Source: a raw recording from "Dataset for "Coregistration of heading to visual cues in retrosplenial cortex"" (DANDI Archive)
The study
The authors image calcium activity in posterior dysgranular retrosplenial cortex of awake, head-fixed mice inside a round, air-floated chamber with visual cues on its wall. They ask how this cortex aligns the sense of heading with visual landmarks. Other recordings in the collection use mouse-driven chamber turning, turning of the mouse itself, or imaging of incoming axons.

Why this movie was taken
It is one of many recordings, not chosen for what it shows, and may be uneventful. A motor turns wall and floor around female mouse SKKS112 (first rotation block, lit according to the protocol). Excitatory neurons express GCaMP6s (Slc17a7-Cre transgenic), brighter when calcium rises from firing. One greyscale two-photon panel; 1.63 µm per pixel, about 780 µm across. The clip runs 0 to 59.6 s, 150 frames about 0.4 s apart, each averaging 4 raw frames (161-760 of 5100), so it starts after the recording began. Timing assumes the paper's 10 frames/s; the file states about 20. Heading starts at 129 degrees and falls by roughly 20 degrees per second; full turns end at 19.1, 37.0 and 54.6 s. Cue positions are not recorded. Sideways motion was corrected, but focus shifts remain; contrast is fixed, smoothing is slight, and the picture may be rotated or mirrored.

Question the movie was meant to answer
Does the activity of individual neurons vary with heading relative to the chamber, and if so, how?

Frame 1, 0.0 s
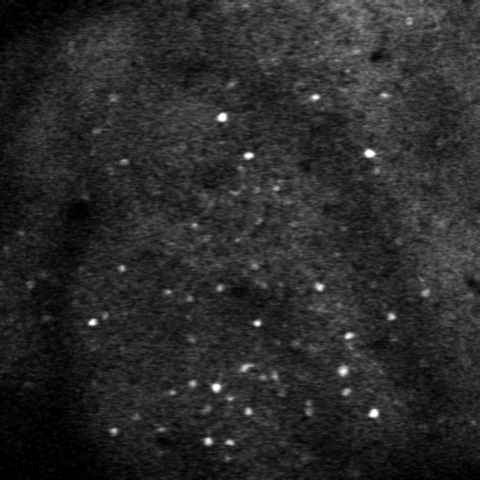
Excitatory neurons of the dysgranular retrosplenial cortex fill this field. From other work, this area receives visual input and head-direction signals from thalamus and postsubiculum, so it is well placed to tie the sense of heading to landmarks. The mouse's head is fixed while wall and floor turn around it, so the vestibular organs report no rotation; heading must be updated from moving cues, the floor underfoot and perhaps the animal's own stepping. If a neuron is tuned to heading, it should fire over the same range of angles on each turn, about every 18 s. GCaMP6s fluorescence outlasts the spikes by a second or more, so peaks will lag firing and look broadened, by tens of degrees at this speed.

At heading 129 degrees, activity looks sparse: roughly forty compact, soma-sized bodies stand out and perhaps a dozen are very bright, while most neurons presumably sit near resting calcium and merge into the haze of dendrites and axons. Dark gaps are probably blood vessels, which carry no indicator. The bright cells may be firing, but high indicator expression or chronically raised calcium would look the same. One frame cannot separate these; repeated rises and falls across turns could.

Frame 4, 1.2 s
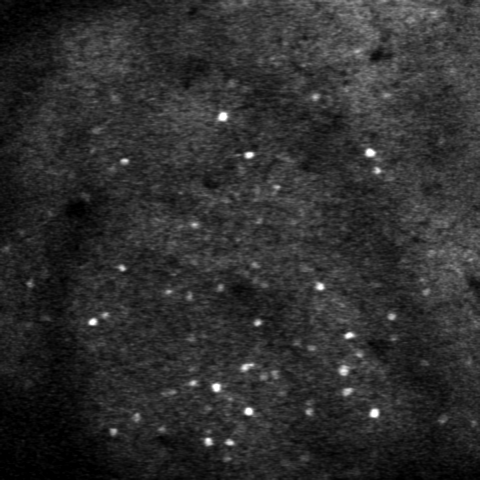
Individual neurons are changing activity independently as heading falls from 129 to about 105 degrees. One neuron toward the densely active end of the field brightens abruptly between 0.4 and 0.8 s and stays bright, while its neighbours hold nearly steady. That isolated, fast rise fits GCaMP6s reporting a burst of spikes better than a focus shift, which should affect nearby cells together. At the opposite end, a small neuron beside a very bright one brightens more gradually, probably as calcium builds up during continued firing.

Near that end, another neuron fades steadily over the interval, as expected when firing stops and calcium is cleared. Several dimmer neighbours also weaken and some dark gaps sharpen, so a slight focus change may contribute.

Most of the brightest cells barely change, so they give no sign of tuning yet. These rises could reflect heading, a passing cue or movement; the same neurons must respond near these angles on later turns.

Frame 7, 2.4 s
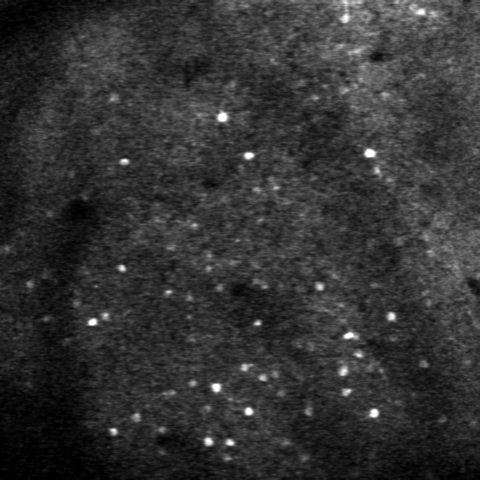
The set of strongly fluorescent neurons is shifting as heading falls from about 105 to about 80 degrees, with some cells gaining calcium signal while others lose it. On one flank of the densely active group, a neuron brightens over successive frames, as expected if continued firing loads it with calcium. A bright neuron not far from it dims in steps, probably because its firing has slowed and calcium is being cleared. Opposite changes in cells this close are hard to explain by a uniform focus change.

At the far edge, away from the dense group, two compact structures appear, one by 2.0 s and the other abruptly by 2.4 s, and neuropil across the field brightens. Their separate, rapid onsets fit newly active cells; sideways drift is too small to bring them in, though focus could help expose them. Focus is a real concern: the neuron beside a steady bright cell fades from a compact body into an elongated trail. Most of the brightest cells remain steady, so no heading preference can be assigned yet.

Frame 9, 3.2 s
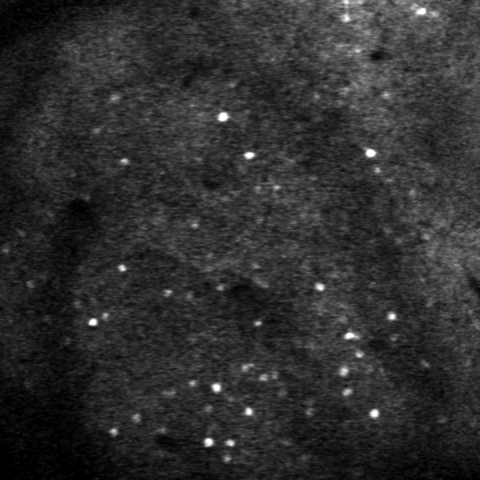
Few neurons give a convincing sign of new firing as heading falls from about 80 to about 62 degrees. The exception lies in the sparse region, where a barely detectable neuron emerges at 2.8 s and persists at 3.2 s, probably as firing begins. The clearest decline is in one isolated neuron, well away from the dense group, which dims at 2.8 s and again at 3.2 s while the brightest cells nearby hold steady. That fits firing that has slowed and calcium being cleared over about a second, the pace expected for GCaMP6s.

Several faint bodies and the surrounding neuropil also weaken. Less input to this cortex could do that, but a small focus shift is at least as likely: the neuron that had smeared into a trail beside a steady bright cell looks compact again, though dim, so its changing shape probably reflects focus more than firing.

The two structures at the far edge persist, so they were not one-frame flickers, which makes real activity more likely.

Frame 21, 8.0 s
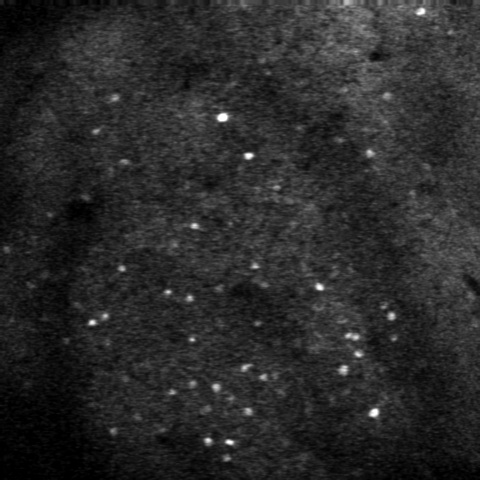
The active set of retrosplenial neurons turns over as heading passes from about 62 degrees through zero to roughly 333, with firing apparently moving from some cells to others. Near the middle of the field, two small neurons on either side of a vessel-like gap emerge around 6.4 s and stay brighter, consistent with calcium from renewed firing. On one flank of the dense group, a neuron peaks near 5.6 s and then weakens, while another close by fades. Such staggered, opposite changes suggest separate inputs or tuning.

Other neurons fall silent or slow down. A bright isolated cell, steady until about 5.6 s, dims sharply and stays dim, and a bright cell within the dense group declines more gradually. Sustained brightness was therefore not just high indicator expression in these two, although a focus shift could contribute. Several other bright cells barely change.

The two far-edge structures part company: one fades to near background by 8.0 s, while the other stays bright throughout. Such separate time courses mark them as two independently active cells. Tuning remains untested until these headings recur.

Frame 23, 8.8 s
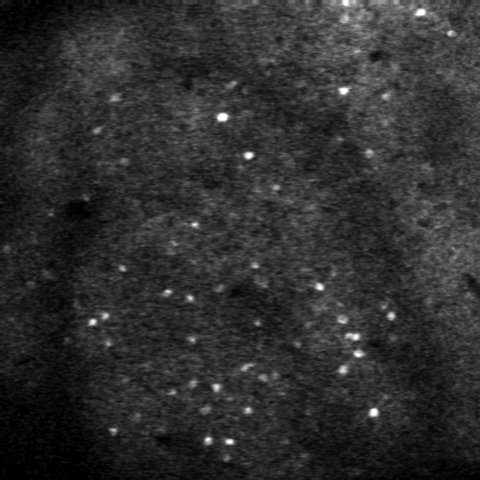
A neuron in the sparse part of the field, far from the dense group, has very probably just fired a burst. Barely visible at 8.0 s, it is faint at 8.4 s and among the brightest cells by 8.8 s, while its two nearest visible neighbours hold steady or dim slightly. That isolated, sub-second climb matches GCaMP6s reporting several spikes in quick succession, and a focus shift would be unlikely to spare the neighbours.

Within the dense group, another cell brightens more modestly with a dimmer centre, as expected because GCaMP6s is largely excluded from the nucleus. A small cell on its outer side fades, so activity again changes cell by cell.

At the far edge, two compact bodies also strengthen, one of them at the place that lit up at 2.4 s and had since faded, so it is probably a cell firing again. A third holds steady, which argues against focus as the cause.

Heading has fallen from roughly 333 to 319 degrees. If the bursting neuron is tuned, it should brighten again near 28 and 45 s; a one-off response would favour movement or another transient input.

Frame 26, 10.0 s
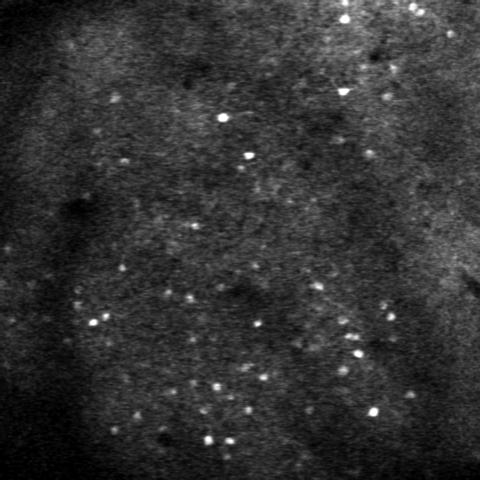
Several more neurons begin or increase firing as heading falls from roughly 319 to 299 degrees, while others go quiet. Below the vessel-like gap in the middle of the field, one neuron brightens stepwise through 9.6 s and stays bright, as expected when successive spikes load GCaMP6s faster than calcium is cleared. A neuron farther along climbs over the same interval, although the elongated structure beside it weakens. Beyond the dense group, a faint, broad cell body appears at 9.2 s and persists.

Within the dense group, one of two touching cells dims while its partner changes little, arguing for separate activity. In the sparse region, a small cell fades almost completely and others weaken, probably as firing stops.

Toward the far edge, the cell that was rising at 8.8 s becomes very bright by 9.2 s and holds, so its activity is real; another body, visible only at 10.0 s, remains uncertain. If these risers share a heading preference, they should brighten again near 28 and 46 s.

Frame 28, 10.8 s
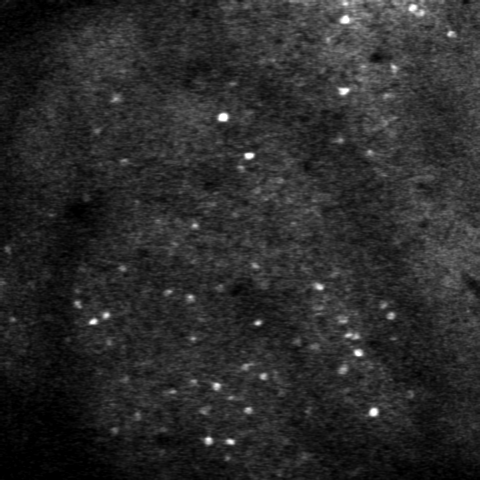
Signal is falling in many of the weaker neurons as heading drops from roughly 299 to 284 degrees, with little convincing new firing. Two neurons in the sparse region dim at different times: one has already faded by 10.4 s, while the other holds until then and weakens by 10.8 s. The very bright cells nearby barely change. Staggered declines fit separate cells firing less as calcium is cleared. However, several small cells in the densely active end and much of the neuropil also weaken, so a slight focus shift probably adds to the loss.

The neuron below the vessel-like gap, which had been building up signal, now starts to decline, so its rise may be ending; one small drop cannot define a tuning range.

Against this trend, a small cell beside the bright pair at one flank, already faintly up at 10.0 s, becomes brighter and more compact at 10.8 s. Its neighbours do not brighten with it, so it has probably begun firing, though focus remains a doubt.

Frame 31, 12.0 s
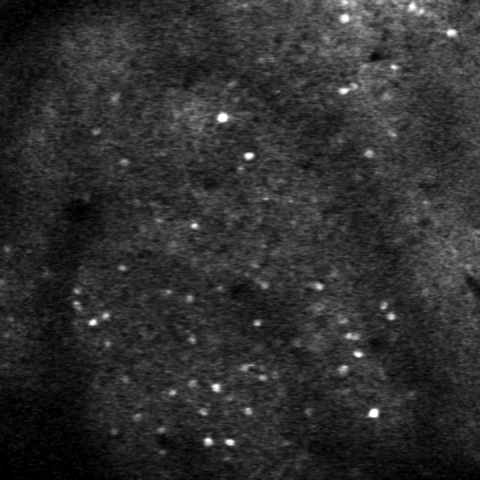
Activity keeps redistributing among retrosplenial neurons as heading falls from roughly 284 to 262 degrees. The largest rise is at the far edge, where one neuron climbs between 10.8 and 11.6 s and stays bright, as a burst of spikes would produce. In the sparse region, one neuron brightens from 11.2 s and stays bright while a fainter body about 50 µm away fades by 12.0 s. Opposite changes that close fit one cell firing more as the other slows, although a tilt in focus remains possible. Between the sparse region and the dense group, an isolated small neuron brightens mainly at 12.0 s, so it may have just begun a burst.

Beside the bright pair at the flank, the small cell noted at 10.8 s persists and a second body emerges next to it from about 11.2 s, making real activity there more likely. The neuron below the vessel-like gap stays weaker, supporting an end to its earlier rise.

Several tiny spots and faint bodies appear only at 12.0 s, some perhaps brought into focus. If these risers are heading-tuned, they should brighten again near 30 and 48 s.

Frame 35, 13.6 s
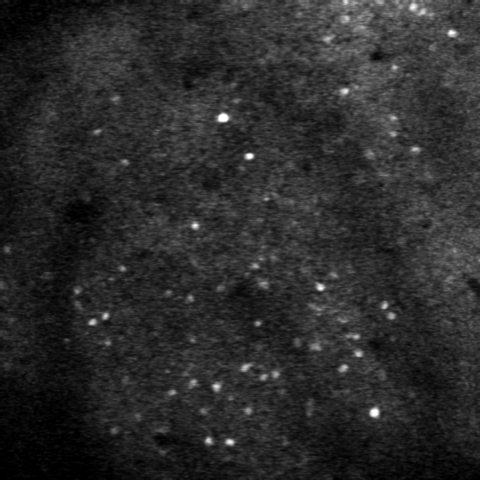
Firing appears to pass between neighbouring retrosplenial neurons as heading falls from about 262 to 233 degrees. In the sparse region, one cell strengthens by 12.8 s while another about 25 µm away becomes faintly visible. A third emerges at 13.2 s, and all three remain visible at 13.6 s. Staggered onsets suggest separate spike trains rather than one shared input. About 75 µm from the last riser, a neuron drops close to the neuropil, but only at 13.6 s, so this may be noise or a brief focus flicker rather than an end to firing.

At the far edge, a bright body dims markedly while another, about 45 µm away, appears around 12.8 s and persists, further support for real activity there. In the dense group, a small cell emerges from 12.4 s and strengthens, while a brighter cell toward the flank dims.

The isolated neuron that rose at 12.0 s remains visible, so it was not a single-frame flicker. Focus may still shape the fainter changes. Heading-tuned risers should return near 31 and 49 s.

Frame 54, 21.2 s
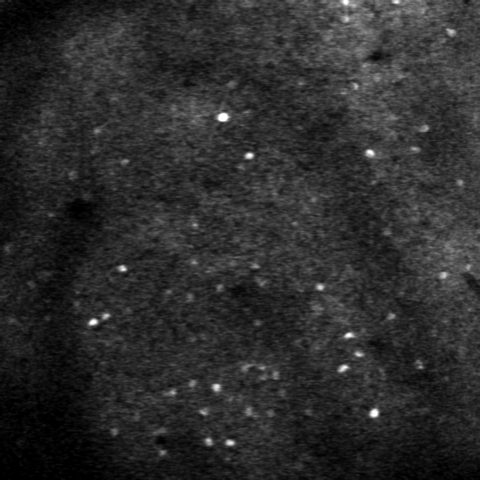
Retrosplenial neurons keep exchanging activity as heading falls from about 233 to 88 degrees, and the first turn ends at 19.1 s. In the dense group, the neuron below the vessel-like gap that rose near 300 degrees is bright again at 14.8 to 16.0 s, near 200 degrees, and fades by 18.8 s; a single narrow heading peak is therefore unlikely for it. A neuron toward the flank dims early, then is bright from 17.6 s onward, suggesting sustained firing. Another, about 55 µm away, climbs sharply from 20.4 to 20.8 s, probably a fresh burst.

In the sparse region, one neuron strengthens from 18.8 s and stays bright, while another about 110 µm away fades almost completely, as expected when calcium is cleared. The latter is the cell that burst at 8.8 s. Wider weakening at 17.6 s could be focus.

Headings below 129 degrees are now recurring. One flank neuron that climbed in the first 2.4 s climbs again between 19.2 and 20.4 s, near 120 to 100 degrees, a first hint of heading-linked firing. The cell that bursts at 20.4 s was also bright over these headings at the start, but one repeat leaves tuning unproven.

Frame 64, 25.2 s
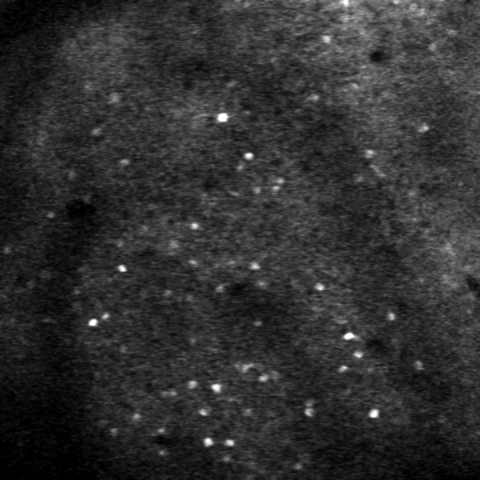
Another set of retrosplenial neurons gains calcium signal as heading falls from about 88 to 8 degrees, while others go quiet. A small neuron between the middle of the field and the sparse region brightens from about 23.2 s and is strongest at 25.2 s, so firing probably continues. In the dense group, one cell becomes distinct at 24.0 s and persists, and a pair nearer the flank strengthens over several frames. Close to a steady bright cell in the sparse region, three compact bodies emerge by 25.2 s. Two of them were also lit at these headings on the first turn, so they may be heading-linked, though shared focus could help expose them.

A flank neuron holds through most of the interval and then weakens, while an isolated bright neuron in the sparse region fades earlier, as expected when firing slows at different times.

The small cell beside the vessel-like gap that rose at 6.4 s brightens again at 24.8 to 25.2 s, at a heading within about 20 degrees. This is a hint of repeated tuning, but only one repeat.

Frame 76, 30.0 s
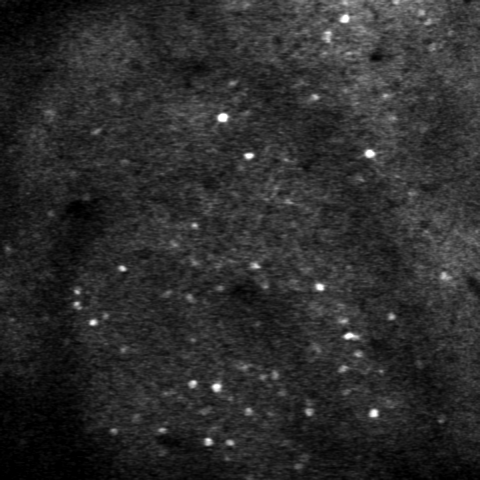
Heading-linked firing gains its best support so far as heading falls from about 8 to 271 degrees. Beside the bright pair at the flank, one small body appears by 29.2 s and two are distinct at 30.0 s. They are at the same places as the two that emerged on the first turn, and their headings match within about 20 degrees.

The burst seen at 8.8 s fails the same test. That sparse-region neuron stays near baseline from 26 to 30 s although its heading recurs near 28 s, so its first response was not simply set by heading. A different sparse-region neuron, the isolated cell that dimmed earlier, jumps by 28.4 s and stays bright, as sustained firing would produce. A neuron about 95 µm from it is strongest between 26.8 and 28.4 s and then fades, while the bodies near the steady bright cell disappear. At the far edge, another cell jumps between 28.8 and 29.6 s, over headings where it was also bright on the first turn. Such different time courses argue against a shared focus change.

One recurrence could still reflect a passing cue or repeated movement; the test is another return near 46 to 48 s.

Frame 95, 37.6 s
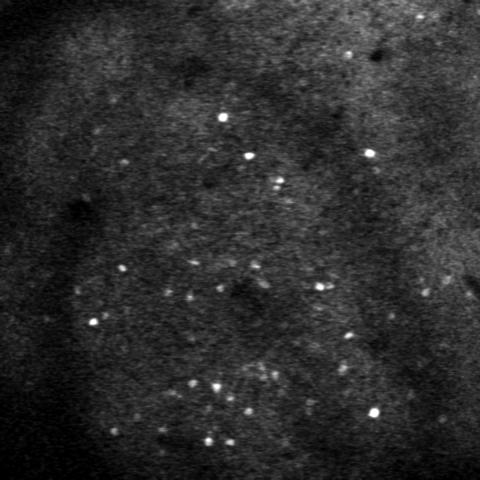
Firing moves to yet another set of retrosplenial neurons as heading falls from about 271 degrees through the end of the second turn at 37.0 s, to roughly 114. The two small flank bodies that returned at 30.0 s fade by 33.6 s, and one stays dark while the other partly recovers from about 35 s. Their main second response is thus limited to part of the turn, which supports heading-linked firing, though one repeat cannot exclude a cue response. A bright neuron near the far edge weakens from 32.4 to 33.6 s and fades steadily after that.

Other cells become active at different times. A body touching a steady bright neuron beyond the vessel-like gap emerges by 33.6 s and persists. A more isolated cell, about 155 µm away, joins by 34.4 s. Between the middle and the sparse region, one neuron begins to brighten at about 36 s and is strong by 37.6 s, when a second, about 15 µm away, is also distinct. The two may share input.

A slight focus shift near 33.6 s may alter faint cells, but not these staggered, lasting changes.

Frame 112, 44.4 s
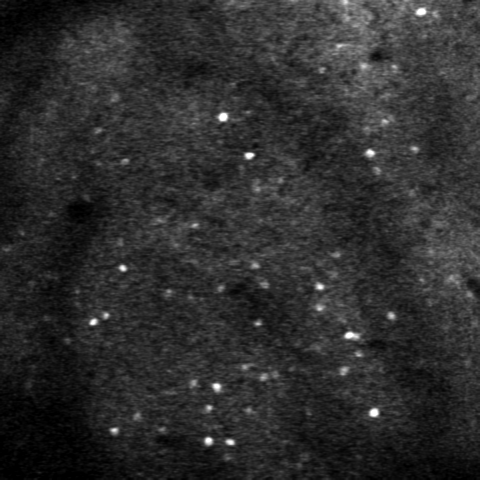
Retrosplenial firing passes through a clear sequence of cells as heading falls from about 114 degrees through zero to 339. Beyond the vessel-like gap, toward one flank, a neuron climbs from 38.8 s, peaks around 40.8 to 42.0 s and then dims. Another joins at about 39 to 40 s and declines more slowly, and a small cell nearby appears briefly, strongest near 43 s. At the far edge, a cell that was dark at 38 s becomes very bright by about 43 s. Meanwhile two close neurons between the middle and the sparse region fade, one by 40.0 s and the other by about 43 s, as calcium is cleared after firing slows. Staggered peaks fit cells preferring successive headings, though passing cues would produce the same order.

The body touching the steady neuron since 33.6 s is gone by 42.0 s, so its response was also limited to part of the turn. The first riser's climb comes near 90 to 50 degrees, but it was silent at these headings at 2.4 and 21.2 s. Heading alone therefore does not explain its response, and the flank neuron that climbed on both earlier passes stays dim this time.

One neuron dims by 40.0 s and recovers by 42.0 s, which a single heading peak would not easily explain. A small focus shift could contribute.

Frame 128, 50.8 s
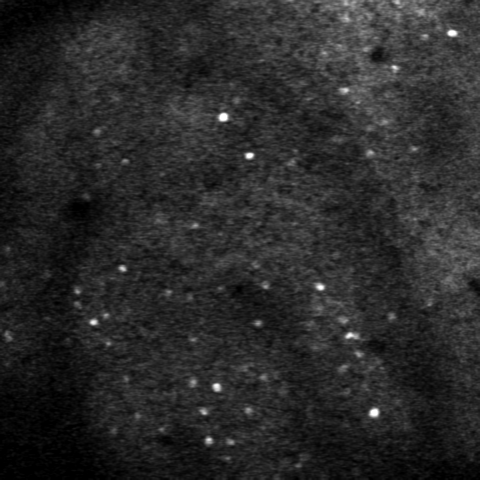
Heading-linked firing now passes the test set earlier, as heading falls from about 339 to 208 degrees. Beside the bright pair at the flank, the same two small bodies become distinct by 46.4 s, near 300 degrees. One peaks about a second after the other, and both then weaken, while the bright pair next to them shows no such cycle. This third appearance at closely similar headings makes a chance burst or a focus shift unlikely, although neurons driven by a particular cue would repeat in the same way.

In the sparse region, activity passes between cells. One neuron, bright at first, fades steadily from 46.4 s, while another about 55 µm away peaks around 46.4 to 47.6 s and is nearly gone by 50.8 s. A third, nearer the far edge, brightens by 48.8 s and stays visible. The neuron that burst at 8.8 s brightens again near 46.2 s, at about 300 degrees, but more weakly, having missed the second turn.

At the far edge, one bright body fades as another emerges at 47.6 s and dominates by 48.8 s. These are not the two cells of the 12.8 s handover, but the new one was bright at overlapping headings on the first turn and silent on the second. Broader dimming by 50.8 s could include focus.

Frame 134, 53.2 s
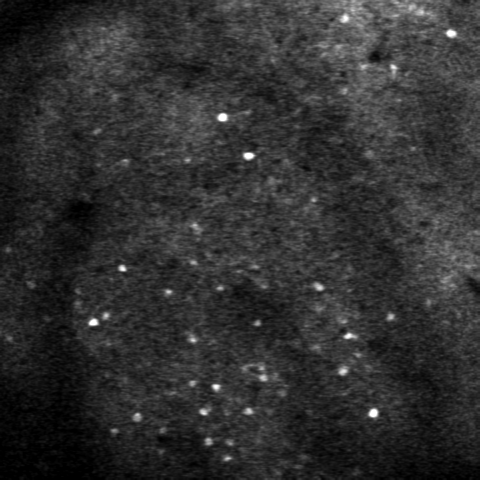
A new set of retrosplenial neurons gains calcium signal as heading falls from about 208 to 157 degrees, while others quieten. At the far edge, a neuron barely visible at 50.8 s is distinct by 51.2 s and stays so, whereas another about 115 µm away fades from around 52.0 s. In the dense group, one cell toward the flank and another on the opposite side strengthen mainly at 52.8 to 53.2 s. The bright neuron beyond the vessel-like gap weakens instead, as expected if its firing slows. Staggered, opposite changes again fit separate inputs or heading preferences. Neuropil across the field also brightens from about 52.4 s, so widespread input, perhaps with arousal or movement, may add to the later rises.

Between these cells, a curved strand about 30 µm long emerges from 51.2 s as a small body beside it brightens. It is too extended to be one cell body, so it is probably a dendrite sharing that cell's calcium rise, or a process exposed by focus.

The flank cell is the one that rose near 17.6 s at a similar heading and was also bright by 34 s on the second turn. Its onsets vary by about 50 degrees, so this is only a hint of heading preference, and these headings will not recur before the clip ends.

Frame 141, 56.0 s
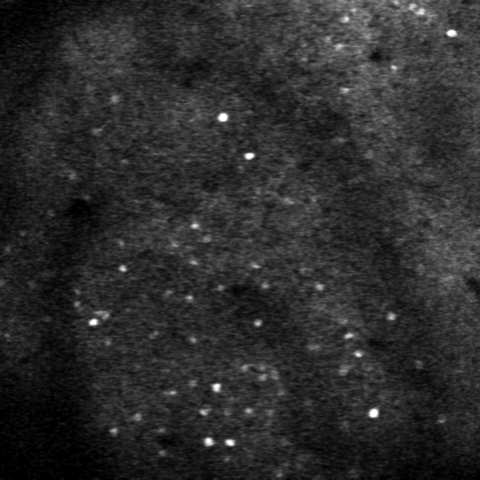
Firing shifts again within the dense group as heading falls from about 157 to 99 degrees, completing the third turn at 54.6 s. Two neurons about 35 µm apart strengthen together by 54.4 s and become very bright, while a third, about 25 µm from one of them, fades almost completely. The pair may share input; their neighbour's opposite change argues against focus as the main cause. Another dense-group cell, already visible, brightens between 54.4 and 55.2 s and stays bright, as a burst of spikes would produce. It is not the cell that rose abruptly at 0.4 to 0.8 s at this heading; that one is fading now, so its first response is not repeated here.

Toward one flank, a neuron fades by 55.2 s as another, about 35 µm away, brightens and holds. The brightening cell is the one that climbed at similar headings at the start of the clip and near 20 s, but it stayed dim near 38 s, so it responds on some passes and not others.

Neuropil across the field stays raised until about 55.6 s and then falls, so part of the general brightening is shared. The curved strand persists although the small body beside it dims, which weakens my suggestion that they shared one calcium rise.

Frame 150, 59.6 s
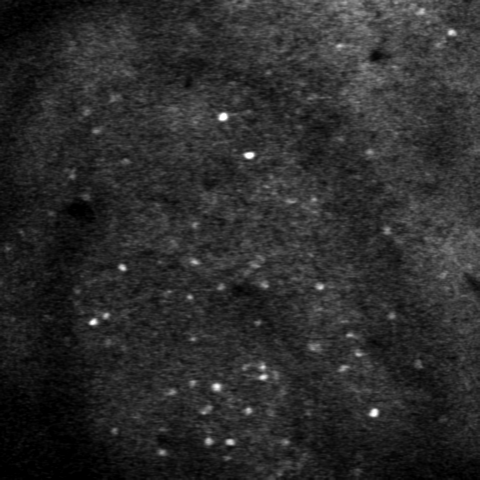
Firing keeps moving between neurons as heading falls from about 99 to 25 degrees, covering angles already sampled on three passes. In the dense group, toward the flank, one cell brightens by 56.8 s, holds to 58.4 s and then weakens, while a neighbour about 35 µm away dims from the start. This cell did not rise at these headings on earlier passes: it was falling near 2.4 and 38.8 s, and already bright, having started much earlier, near 21 s. The flank rises noted near 2.4, 21.2, 38.8 and 56.8 s therefore do not come from one repeating neuron.

The neuron below the vessel-like gap fades steadily to near baseline by 58.4 s, as calcium clearance predicts. Beside the curved strand, two compact bodies about 17 µm apart jump together by 59.2 s and persist, probably a burst with shared input.

The neuron that had smeared into a trail at 2.4 s is no longer visible, and the bright cell beside it is dim, so neither repeats its first-turn brightness. Overall, a few neurons repeat at some headings while many do not, and head-direction and cue responses remain unseparated.

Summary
Excitatory neurons of the dysgranular retrosplenial cortex took turns being active as wall and floor rotated around a head-fixed mouse. From other work, this area is densely connected with visual areas and contains head-direction cells [PMC6013279], and retrosplenial cortex receives a strong head-direction drive from thalamus [PMC10932540]. Here the turning head's vestibular signal is absent, so heading must come from cues, floor or stepping. GCaMP6s reported bursts as fast rises and slowing as decay over a second or more.

Activity was sparse, with roughly forty bodies distinct at first, and it changed cell by cell. A sparse-region neuron fired a probable burst at 8.4 to 8.8 s, near 320 degrees; it stayed silent at that heading on the second turn and returned only weakly on the third. Two small cells beside the bright flank pair appeared at 10 to 12 s, 29 to 30 s and 46 to 47 s. Other cells rose and fell in sequence from 38.8 to 44.4 s, and two close neurons brightened together by 54.4 s as neuropil brightened across the field. A few cells stayed bright throughout. Slight focus shifts probably shaped some of the fainter changes.

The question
The movie answers it partly. Individual neurons clearly vary in activity during rotation, and a minority do so with heading. The best evidence is the two flank cells. They rose on all three turns and peaked near 265 to 280 degrees in one cell and 250 to 265 in the other, with the second usually about a second later. Each also had a smaller rise elsewhere, so the preference is not absolute. The bright pair beside them did not repeat, which argues against a rotation-locked focus shift, though a small one cannot be excluded. Among about a hundred of the brightest bodies, eight peaked within 40 degrees on all three turns, where about two would be expected by chance. Most did not repeat this way: about a quarter had a strong response on only one turn. Flank rises near 2.4, 21.2, 38.8 and 56.8 s do not come from one repeating cell. One flank neuron did climb near 120 to 90 degrees at the start, near 20 s and near 55 s, but not near 38 s. Three turns at one speed and direction cannot separate heading from cue or movement.

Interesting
1. Two sparse-region neurons and one at the flank stay very bright from start to end. They could fire continuously, or simply carry high indicator or resting calcium. One of the sparse-region cells was dimmer by roughly a quarter for much of 14 to 26 s, so its brightness is not entirely fixed, though focus could cause that. Recording from those cells electrically, or adding a calcium-independent marker, would settle it.

2. Neighbours sometimes change oppositely (25 to 55 µm apart) and sometimes rise together (17 µm apart at 59.2 s). Heading preferences may be intermixed, with some local shared input. Confidence is moderate for the opposite changes, low for shared input. Correlations against distance, after neuropil subtraction, would test it.

3. One isolated sparse-region neuron was bright until 5.6 s, dim to about 18 s, partly recovered, then stayed bright from 28.4 to about 46 s, roughly a full turn, and was dim at the end. Its activity does not follow heading, so behavioural state, or a slow focus drift, probably matters. Confidence is low. Many more turns, with running and pupil tracking and focus monitoring, would test it.

